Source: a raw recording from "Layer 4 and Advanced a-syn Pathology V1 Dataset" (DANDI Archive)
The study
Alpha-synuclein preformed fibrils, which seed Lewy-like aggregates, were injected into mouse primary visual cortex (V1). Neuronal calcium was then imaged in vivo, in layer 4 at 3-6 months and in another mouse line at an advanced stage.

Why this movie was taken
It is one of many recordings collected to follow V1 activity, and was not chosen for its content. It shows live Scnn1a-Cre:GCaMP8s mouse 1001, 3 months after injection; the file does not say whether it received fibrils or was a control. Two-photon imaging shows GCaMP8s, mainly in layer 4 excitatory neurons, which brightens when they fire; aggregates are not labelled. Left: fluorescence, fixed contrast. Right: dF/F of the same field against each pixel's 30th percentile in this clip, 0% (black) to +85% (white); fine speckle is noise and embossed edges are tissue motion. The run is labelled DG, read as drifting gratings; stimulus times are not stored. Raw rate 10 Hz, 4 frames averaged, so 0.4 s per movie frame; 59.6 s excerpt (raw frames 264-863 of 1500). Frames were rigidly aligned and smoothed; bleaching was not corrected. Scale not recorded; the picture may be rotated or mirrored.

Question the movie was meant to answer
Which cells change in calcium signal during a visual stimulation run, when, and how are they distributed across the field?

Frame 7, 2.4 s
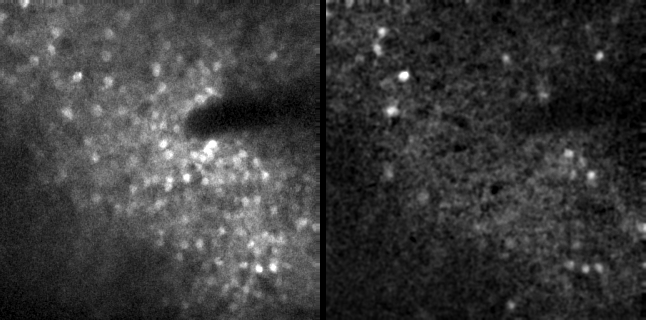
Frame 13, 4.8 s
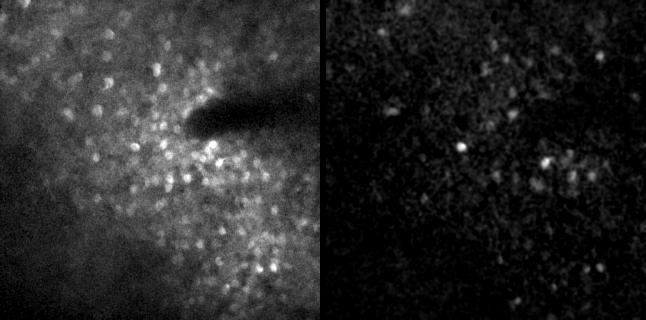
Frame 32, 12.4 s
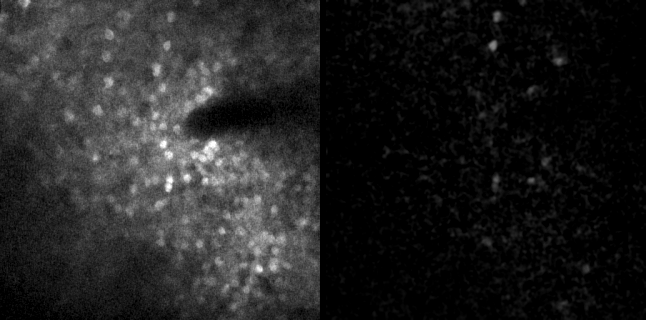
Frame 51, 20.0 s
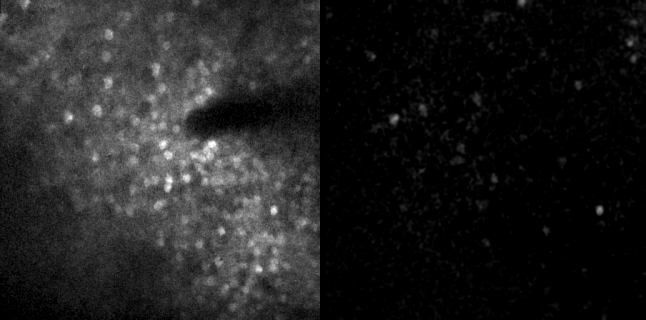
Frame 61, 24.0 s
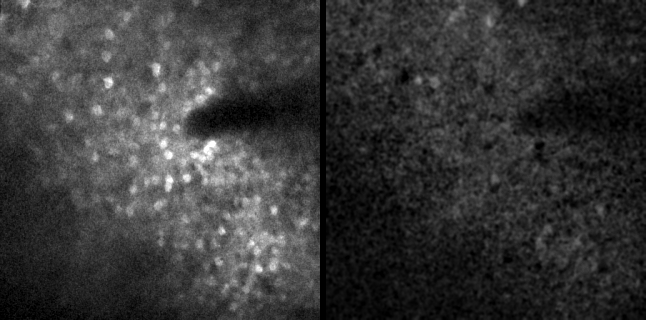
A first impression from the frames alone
A persistently active cell early in the clip becomes a persistent dark disc late in the clip. Frames: the middle cell of the row is raised at 1.6-2.4 s and appears again at 6.8, 8.4, 10.0, 12.4 and 13.6 s. At 8.4 s it is almost the only raised soma in the lower right. At the same position a dark disc persists at 50.8, 51.2, 52.4, 57.2 and 57.6 s, while the surrounding neuropil is raised. The notes do not link the two. Inference: a change over tens of seconds in excitability, adaptation or inhibition is possible. Slow axial drift moving this soma out of focus is a strong rival.

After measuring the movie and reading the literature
One neuron dims steadily for a minute
In a one-minute recording of mouse visual cortex, 1 of 224 detected cells loses nearly half its glow in a steady ramp that its neighbours do not share; it ends as a 'dark disc' only because brightness is shown relative to its own baseline, and the cause is not established.

The cause of this event cannot be decided from the clip. The tests that would decide it, the rest of the run, a structural channel or a z-stack, are not available, and the one test of irregular firing that could be run came out against it.

What is seen is firm. The middle cell of the lower-right row starts among the brightest 1% and dims throughout: neuropil-subtracted 10-s medians 239, 211, 188, 178, 156, 130. It is 1 of 224 cells with a correlation to time below -0.8, and surrogate traces of the other cells never reach its steadiness (-0.91 from 8 s, against -0.80 at most in 300 runs). The size of the change is not special: 9 of 224 cells fall and 14 rise by more than 30% per minute.

The first reader correctly linked bright soma and dark disc. The disc is not a suppressed state. Each pixel is divided by its own 30th percentile, so a falling cell must end black, visibly so only when the surround is lifted. The cell ends brighter than 92% of its peers.

Field-wide bleaching is excluded. The reader's refutation tests, parallel dimming and lost sharpness, are not met: 33 neighbours have a median slope of +0.05 per minute, sharpness is stable, and image correlation does not fall with lag, while it does in other3. Yet 1 neighbour falls and 3 rise, the falling footprint is small (31 against 45 px) and a residue lies about a pixel away. A small local focus shift remains at about 25%.

Bleaching confined to this cell is also about 25%. Brightness over the whole clip does not predict decline (rho -0.015), although early brightness does (rho -0.22). Linear and exponential courses cannot be separated.

A waning tonic calcium elevation is the leading single reading, about 40%, and is inferred. The sensor itself decays in under a second. Against spiking, variance is no higher than in matched cells, while simulated Poisson firing at 5-100 Hz should have raised it. Raised resting calcium or a near-saturated indicator fits better than irregular firing.

Cells pass the same rule in 3 of 5 other movies, but none is a clean repeat. Treatment is unknown, so nothing follows about alpha-synuclein. No source paper was found. The nearest paper opened shows adaptation and afterhyperpolarisation over tens of seconds in ferret visual cortex. New here is one unexplained ramp in one cell.

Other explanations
1. Bleaching of this cell alone, about 25%. For: no excess variance; bleaching of a calcium-loaded indicator could be cell-specific (inference); the exponential fit (time constant 106 s) cannot be told from linear once autocorrelation is allowed for (AIC difference 1.3). Early brightness correlates with loss (Spearman -0.22, p 0.0008), and 6 of the 20 cells brightest at 6-16 s fall by 0.30/min or more against 1 rising that much. Against: ranked by whole-clip mean, brightness does not predict slope (Spearman -0.015, p 0.82), and only 2 of the 21 brightest fall >30%/min while 2 rise, so the early correlation looks like regression to the mean.
2. Local axial movement or a partly sectioned soma, about 25%. For: falling footprint 31 px against median 45 and 10th percentile 34 for 38 other active cells; dimmer residue about 1 px away; balanced falls and rises at looser thresholds (9 with r < -0.5, 9 with r > 0.5; 1 faller and 3 risers among 33 neighbours), as tilt or independent activity could give. Against: no progressive image change, sharpness stable, strict rule 1 fall and 0 rises, lateral shift about 0.3 px. Whole-field measures do not exclude a small local shift.
3. Field-wide bleaching or laser change: excluded; field median 109.6, 100.4, 103.0, 104.3, 99.1, 101.7 per 10 s.
4. Display or neuropil subtraction: excluded for the fall (raw disc, never-clipped pixels, factors 0.7 and 1.0), but fully responsible for the disc being black.
5. Inhibition below rest: no support; it ends in the top 8% of brightness.
6. Fibril effect: untestable; treatment unknown, aggregates unlabelled.
Other or mixed, about 10%.

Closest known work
Nearest: PMC4224415 (opened by passages). Same: visual cortex neurons adapt during 20 s of driven firing and then show slow afterhyperpolarisation lasting about 30 s, so waning over tens of seconds is known. Differs: ferret slices and some in vivo cells, injected current, electrodes, membrane potential rather than somatic calcium. Left as new: only one minute-long, neighbour-independent ramp in a single mouse V1 soma, cause unknown.
PMC8643497 (opened by passages): cortical two-photon imaging after striatal fibrils, more frequent and larger transients in S1 layer 2/3; passages read show no slow single-cell decline.
PMC11232372 (opened by passages): calcium-loaded 'GCaMP-filled' neurons that do not join evoked activity, in neonatal slices; here field-locked rises persist, though neuropil may contaminate.
PMC9699699 (opened by passages): nuclear filling and aberrant dynamics with long GCaMP expression; nuclear filling was not measured here.
PMC7318612 (opened by passages): axial motion changes intensity, though roughly 10 um somata relatively little for a few microns.
PMC10060165 (opened by passages): jGCaMP8s half-decay 198 ms in flies, bleaching similar to jGCaMP7f, saturates at fewer spikes than jGCaMP7.

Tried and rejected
Linear against exponential as an argument against bleaching: withdrawn, AIC difference 1.3 with about 35 effective samples.
'No cell rises' as an argument against drift: true only for the strict rule; 14 of 224 rise >30%/min from 8 s.
Bleaching read from riding transients: coupling to neuropil 0.92, 1.16, 1.47 but 1.24, 1.40, 1.43 in never-clipped pixels, so undecided.
Irregular tonic firing: excess variance predicted, none found.
Field-wide bleaching: field flat after 10 s.
Parallel dimming and lost sharpness, the reader's refutation tests: not seen.
Recovery later in the run or on another day: could not be run.
Raw data handling: 4-frame averaging, rigid alignment and resizing act on all cells alike and should not dim one cell; local non-rigid shift is uncorrected. The excerpt hides onset and recovery, and the clip-based 30th percentile makes the dark disc.
A last search was refused at the limit.

